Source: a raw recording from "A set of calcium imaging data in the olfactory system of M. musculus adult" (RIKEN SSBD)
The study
In vivo two-photon GCaMP imaging of the adult mouse olfactory system (sensory neurons, their axon terminals in glomeruli, and mitral/tufted cells), comparing activity during different nasal airflows and during odors at several dilutions.

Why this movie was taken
It is one of many recordings in a mixture and concentration series under periodic or continuous airflow. It shows olfactory bulb mitral/tufted cells (dendrites in glomeruli, inferred) expressing GCaMP (variant not recorded), brighter when calcium rises. Odor: valeraldehyde + amyl acetate 'VALaa' 1:100000 (read from the file label; proportions unknown). Airflow is periodic, one artificial sniff per 0.6 s (inferred). Odor onset is not recorded; about 48 s, the first of six presentations, is inferred from signal timing in sampled trials. Both panels show the same 509 x 24 µm strip (0.66 µm per pixel, enlarged 3x). Top: fluorescence in gray. Bottom: dF/F against the 41-46 s mean, 4 µm blur: black no change, red +30%, yellow +80%, white +150% or more, blue -25%, cyan -50%. 188 frames, 0.106 s apart, each the mean of 3 scans, cover 41.0-60.8 s of 315 s. No motion or bleaching correction; detector offset not subtracted.

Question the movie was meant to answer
Does fluorescence in the strip change with the sniff cycle or around the inferred odor time, and if so where, when and in which direction?

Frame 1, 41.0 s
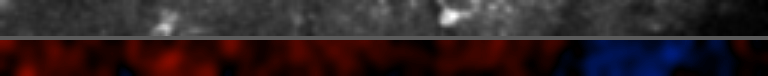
Mitral and tufted cells, the olfactory bulb's output neurons, each send an apical dendrite into one glomerulus, where the tuft receives glutamate from sensory axons that share a single odorant receptor. Periglomerular, short-axon and granule cells inhibit them, so their calcium can rise or fall. In other work, sensory neurons respond to airflow pressure as well as odor, so sniffing alone can pace the bulb. GCaMP reports calcium entering through voltage-gated channels and NMDA receptors, smoothed by the sensor's slow decay. Here artificial sniffs arrive every 0.6 s, and the first valeraldehyde and amyl acetate pulse is inferred about 7 s from now; the test is which domains follow airflow, odor or both.

For now the network is presumably at its odor-free baseline. Resting GCaMP fills a mottled neuropil, with two compact bright profiles, perhaps somata or thick dendrites. Calcium signal sits modestly above its 41–46 s mean across much of the strip, most around the dimmer bright profile, while a domain roughly 100 µm wide, beyond the brightest profile, sits below it. That width suits a glomerulus, so neighbouring glomeruli may occupy different sniff phases or receive different inhibition. One frame cannot separate this from slow drift or tissue movement, and this frame is itself part of the baseline.

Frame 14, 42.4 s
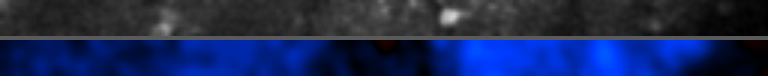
Before the inferred odor time, the dendritic domains beyond the brightest profile already rise and fall with the airflow. Their calcium signal peaks near 41.4 and 42.0 s, one 0.6 s sniff apart, and is low at 41.2 s and again now, swinging roughly 20–25% either side of its mean. The likely drive is pressure-sensitive or ambient-odor input from sensory axons, followed by calcium clearance and perhaps inhibition.

The domains keep different phases. The farthest falls back first, while its neighbour is still slightly above mean at 42.2 s. The stretch before the brightest profile dips slightly as these two peak, then rises 0.1–0.3 s later; delayed input or early periglomerular inhibition could do this. The more distant neuropil follows more weakly.

The low domain at 41.0 s was therefore probably a sniff phase rather than slow drift. In a companion recording of this field under continuous airflow the rhythm is absent and the farthest domain varies by only 1–2%, so the animal's own breathing or heartbeat is not its source. Tissue movement caused by the air pulses remains possible, but a single uniform brightness change cannot explain the staggered domains.

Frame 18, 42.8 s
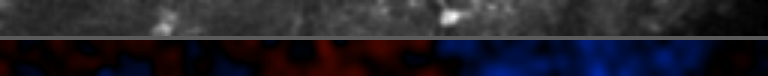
A third sniff cycle now crosses the dendritic domains in sequence, still without the inferred odor. The mitral/tufted tufts in the farthest domain lead, with calcium above mean by 42.5 s while their neighbour, next to the brightest profile, is still slightly below. Both are high at 42.6 s, 0.6 s after the previous peak, and then fall below mean by 42.8 s. The stretch before the brightest profile peaks at about 42.7 s and stays slightly raised as they fall.

This repeated order fits glomeruli with different latencies to airflow, probably set by receptor sensitivity, sensory-axon drive and local inhibition. The late stretch is already slightly above mean at 42.6 s, so it looks more delayed than opposite-going, which weakens my earlier suggestion of early inhibition there.

The roughly 0.2 s fall needs a fast sensor, but in other work GCaMP6f in tufted and mitral cells does follow each sniff (PMC7378796). Movement driven by the air pulses could steepen it, yet the staggered onset argues against one uniform shift explaining everything.

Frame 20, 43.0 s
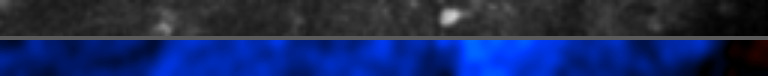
The mitral/tufted network is now in its low-calcium phase between sniffs, and the trough has spread across nearly the whole strip. The domains beyond the brightest profile were already falling, and they deepen sharply by 42.9 s. The late stretch before that profile drops from slightly raised to below its mean within about 0.1 s. By 43.0 s the farthest domain is partly recovering, while its neighbour reaches its deepest low of this cycle, roughly a quarter below mean. That keeps the farthest domain in the lead, and the low comes 0.6 s after the one at 42.4 s.

Between sniffs, sensory glutamate release probably wanes, calcium channels close and pumps clear calcium. Inhibition from granule or short-axon cells could synchronise the fall across glomeruli. The brightest profile dims by about 15%, much like the neuropil before it, so whether soma or thick dendrite it follows the same airflow rhythm. The domain before the dimmer profile falls only about 10%, so the loss is not equal everywhere. The nearly dark far edge stays near its mean but has too little signal to interpret.

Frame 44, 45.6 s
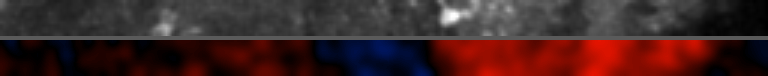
The bulb is still paced by airflow before the inferred odor: mitral/tufted calcium keeps rising and falling without settling at a new level. The farthest domain leads again. At 44.3 s it is already well above its mean while its neighbour is near baseline; by 45.1 s it is back near its mean while the neighbour and the more distant neuropil are still raised. Both are low at 44.7 s and high now, roughly 20% above mean, on the 0.6 s rhythm seen since 41.4 s. Over the sniffs so far the neighbour trails the farthest domain by about 0.05 s and the more distant neuropil by about 0.1 s, delays that probably reflect each glomerulus's receptor sensitivity and local inhibition.

The late stretch before the brightest profile is slightly below its mean as these domains peak now, yet it rose with them at 43.9 and 44.4 s. Its relation to the sniff therefore changes from cycle to cycle, so it is not in steady opposition. It probably adds slower, irregular activity of its own to a delayed airflow input; under continuous airflow this same stretch is the most restless of the field.

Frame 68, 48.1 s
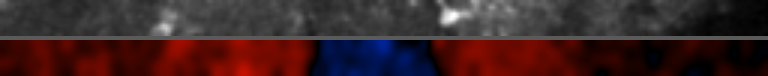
The mitral/tufted network stays locked to the artificial sniff through the inferred odor time, with no clear odor response yet. Lined up by position in the 0.6 s cycle, these moments repeat the known order: the farthest domain leads, slightly above its mean at 47.2 s while every other domain is low. It is already below its mean at 46.4 s, when its neighbour and the late stretch before the brightest profile are slightly raised. Calcium is low almost everywhere at 46.0 and 47.7 s. At 48.1 s the farthest domain is back near its mean while its neighbour stays raised.

Neuropil around the dimmer bright profile is up about 15% at 48.1 s, its ordinary sniff peak, so nothing here suggests arriving odor.

The late stretch is the exception. From about 46.6 s it sags, nearly missing its sniff peaks at 46.9 and 48.1 s and reaching about 20% below its mean at 47.2 s, while its neighbours keep their usual swing. This is probably its own slower activity, perhaps a spell of inhibition, since it wanders by similar amounts under continuous airflow. Because it starts before the inferred odor time and involves one domain, neither odor nor a focus shift explains it well.

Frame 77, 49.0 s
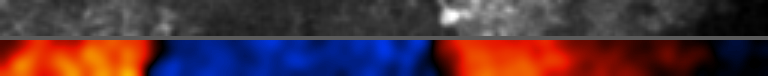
Two glomerular domains now give the first candidate odor response. Mitral/tufted calcium follows the sniff through a shared low at 48.4 s, a rise of at most about 25% at 48.6 s and another fall by 48.8 s. By 49.0 s the domain before the dimmer bright profile jumps within one frame from about 12% below its mean to about 40% above, with patches over 60%, revealing tangled, probably dendritic texture. The neighbour beyond the brightest profile rises almost as far, to about 37%, where at the matching sniff phase at 42.5 s it was still slightly below its mean. The usually leading farthest domain is only about 10% up, close to its ordinary value for this phase. The neighbour therefore overtakes it by added drive, which favours odor over airflow alone; a true change in timing cannot be resolved at this frame spacing.

Probably these glomeruli's receptors bind valeraldehyde or amyl acetate, and glutamate release recruits their tufts. The brightest profile rises too, to about 15% above mean. The whole stretch between the two bright profiles stays about 14% below its mean; lateral inhibition could contribute, but this is no deeper than its ordinary sniff trough. Focus shift cannot easily explain such sharply bounded opposite changes, but persistence remains untested.

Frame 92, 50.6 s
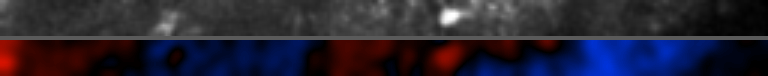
The odor response is now convincing: the domain before the dimmer bright profile is strongly recruited on two successive sniffs. Its mitral/tufted tufts average about 140% above mean at 49.3 s and 135% at 49.9 s, exceeding 150% in places and lighting up fine dendrites within a fixed, sharp edge. Calcium is still about 70% above mean in the trough at 49.6 s, then falls through 70% at 50.1 s to about 5% by 50.6 s. Probably odor-driven glutamate outlasts each sniff, or GCaMP decays too slowly to reset, until odor clears or adaptation and inhibition end the drive.

The neighbour beyond the brightest profile peaks near 73% on both sniffs and near 40% on a third at 50.3 s. It returns near its mean between them, still some 20–25 points above its usual trough, so it too holds residual calcium. The brightest profile joins, peaking 45–50% above mean. The farthest domain keeps about its ordinary airflow swing.

The neuropil just past the dimmer profile is suppressed meanwhile. It normally rises 12–16% each sniff, but on these two only regains its mean and dips to 19% below, then recovers its peak at 50.4 s. A companion recording with the odors named in reverse order shows the same loss. Lateral inhibition from the recruited glomeruli probably contributes, as excitation and suppression are linked across mitral/tufted glomeruli in other work (PMC11908152), though weaker sensory input could add.

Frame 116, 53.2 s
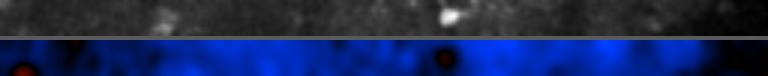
The strong odor response has ended, and the mitral/tufted network is back to following airflow. The domain before the dimmer bright profile, which averaged about 140% above mean at its peak, now reaches only about 10% at 51.1, 52.3 and 52.8 s and is near or below its mean at 51.5, 51.9 and 53.2 s. Probably odor cleared, so receptor-driven glutamate fell back to its airflow level, although adaptation or inhibition could also have ended the drive.

The old order survives: the farthest domain is high at 51.5 s while its neighbour is only weakly raised, yet near its mean at 52.3 s while the neighbour stays up. Neuropil past the dimmer profile is again up about 15% at 51.1 and 52.3 s, its ordinary sniff peak, so its suppression during the odor has lifted.

The brightest profile alone has not fully returned. Its lows reach only about its mean or slightly below, against roughly 14% below before odor, while the domains around it dip as deeply as ever. Calcium probably lingers in this soma or thick dendrite, or its firing stays raised. The nearly strip-wide low at 53.2 s otherwise matches 43.0 s, one sniff phase with no evidence of lasting post-odor inhibition.

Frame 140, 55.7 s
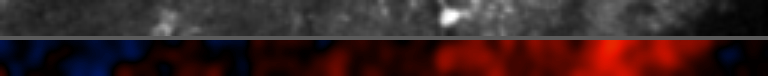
The mitral/tufted network remains in airflow-following mode, with no second odor response. Ordered by position in the 0.6 s cycle, these moments come from several sniffs but fit one sequence. The farthest domain rises almost alone at 54.4 s, reaches roughly 20% above its mean at 55.7 s as its neighbour joins it, and most of the strip is up at 54.0 s. It then falls first: at 55.3 s it is back near its mean while the neighbour and the neuropil past the dimmer bright profile stay raised, and at 54.9 s it is deepest in a shared low. So it leads both rise and fall, probably through earlier sensory input and equally early clearance or inhibition.

The strongly odor-recruited domain stays within about 10% of its mean, showing no lasting excitation. The late stretch is slightly raised at 54.0 and 55.7 s and rises with the farthest domain at 54.5 s, but lags it at 55.2 s, the same cycle-to-cycle variability as before odor.

The brightest profile still swings with the sniff around a raised level, its lows only about 5% below the pre-odor mean. Because the domains beside it reach their usual depth, lingering or continued local calcium explains this better than focus drift.

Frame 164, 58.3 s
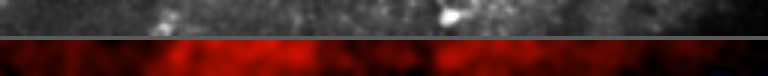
The mitral/tufted network keeps following the artificial sniff about seven seconds after the odor response ended, with no second response. Aligned to the 0.6 s cycle, these moments repeat the established order: the farthest domain is the only one at its mean at 57.4 s while the rest are low, most domains are raised together at 57.0 s, and by 58.3 s the farthest has faded towards its mean while its neighbour stays up. At 56.1 s both fall roughly a quarter below mean.

At 58.3 s the neuropil just past the dimmer bright profile rises about 20% over roughly 100 µm with a fairly sharp far edge, so it is probably its own late-phase glomerulus. The odor-recruited domain beside it rises only about 7%, so odor drive and airflow drive favour different glomeruli, presumably through receptor identity and input strength. The late stretch briefly exceeds its usual swing, about 20% above mean at 55.9 s, again independently of its neighbours.

The brightest profile's lows at 56.1 and 57.4 s are about 5% below the pre-odor mean. That is still shallower than the roughly 14% of odor-free sniffs, so its raised level is fading slowly but not yet gone.

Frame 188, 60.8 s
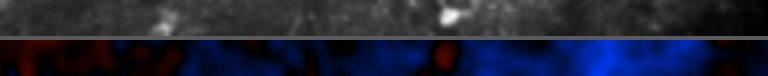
The mitral/tufted network ends the clip still locked to the sniff, about 10 s after the odor response, with no second response. Aligned to the 0.6 s cycle, calcium in the farthest domain leads at 58.7 s, about 18% above its mean while the others are near theirs. Its neighbour and the neuropil past the dimmer bright profile have joined by 60.0 s, and in another cycle they stay up at 59.5 s after the farthest has slipped below its mean. The farthest is again deepest at 60.8 s, the low is nearly strip-wide at 59.1 s, and by 60.4 s the farthest is recovering while its neighbour remains lowest.

The odor-recruited domain is still at about its mean at 60.8 s as the others fall; its weak airflow input trails the farthest domain by about 0.1 s, a lag as long before odor as after it. The late stretch is modestly raised with the others at both 60.0 and 59.5 s, so these sniffs show delay without opposition. The brightest profile's lows have deepened again to about 13% below mean, close to their pre-odor depth, so its after-effect took roughly 10 s to fade.

Airflow therefore gives staggered, modest modulation, while odor adds a brief, strong, glomerulus-specific rise with suppression next to it. One presentation cannot show how reliable that is.

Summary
Mitral and tufted cells receive glutamate from sensory axons in glomeruli, each served by one receptor type, while local interneurons inhibit them. Their GCaMP signal therefore reports input, the cells' own firing and inhibition together, smoothed by sensor decay. Before the inferred odor, calcium rose and fell with each 0.6 s artificial sniff, by about 20–25% in the two domains beyond the brightest profile and 8–15% elsewhere. The farthest domain led its neighbour by about 0.05 s and the rest by about 0.1 s. The stretch before the brightest profile also wandered irregularly on its own.

At 49.0 s the domain before the dimmer bright profile and the neighbour beyond the brightest one rose strongly together. The first averaged about 140% above its mean at 49.3 and 49.9 s; the neighbour peaked near 73% on both sniffs and 40% on a third. The brightest profile reached 45–50%. Meanwhile the neuropil just past the dimmer profile lost its sniff peaks. By 50.6 s the response had largely ended, probably through odor clearance, adaptation or inhibition, although the brightest profile took about 10 s to settle. Airflow-paced modulation continued to 60.8 s.

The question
The movie answers largely. Fluorescence changes with the sniff in nearly every domain, at a fixed 0.6 s period and with staggered phases. A companion recording of the field under continuous airflow lacks this rhythm, so it depends on the air pulses and not on the animal's own breathing, although tissue movement caused by the pulses is not excluded. Around the inferred odor time, two domains and the brightest profile rise from 49.0 s and mostly subside by 50.6 s. The neuropil just past the dimmer profile falls about 10 points below its usual sniff average for those two sniffs, against ordinary variation of 1–2 points, and does so again in the companion recording with the odors named in reverse order. Odor onset was itself inferred from signal timing, and only one presentation is covered here.

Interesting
Odor and airflow favour different domains. The most odor-responsive domain follows airflow weakly, while the farthest follows airflow well and barely responds to odor. Receptor identity may set mechanical and chemical sensitivity separately. I am fairly confident of the difference, not its cause; airflow-pressure and odor-dose series with sensory-axon imaging would test it.

Odor suppresses a glomerulus-sized stretch beside the strongest responder. Lateral inhibition could cancel its airflow drive; in companion recordings the suppression is only 2–4 points under continuous airflow, when there is little sniff drive to cancel. Confidence in the suppression is fairly high, in the mechanism low; GABA receptor block or sensory-axon imaging would separate inhibition from weaker input.

The brightest profile stays raised after its glomerular surroundings recover, fading over about 10 s. It may be a soma or thick dendrite that clears calcium slowly, or a cell that keeps firing. The companion periodic recording shows a similar but shorter tail. Confidence is moderate; voltage or spike recording from that cell would distinguish the two.

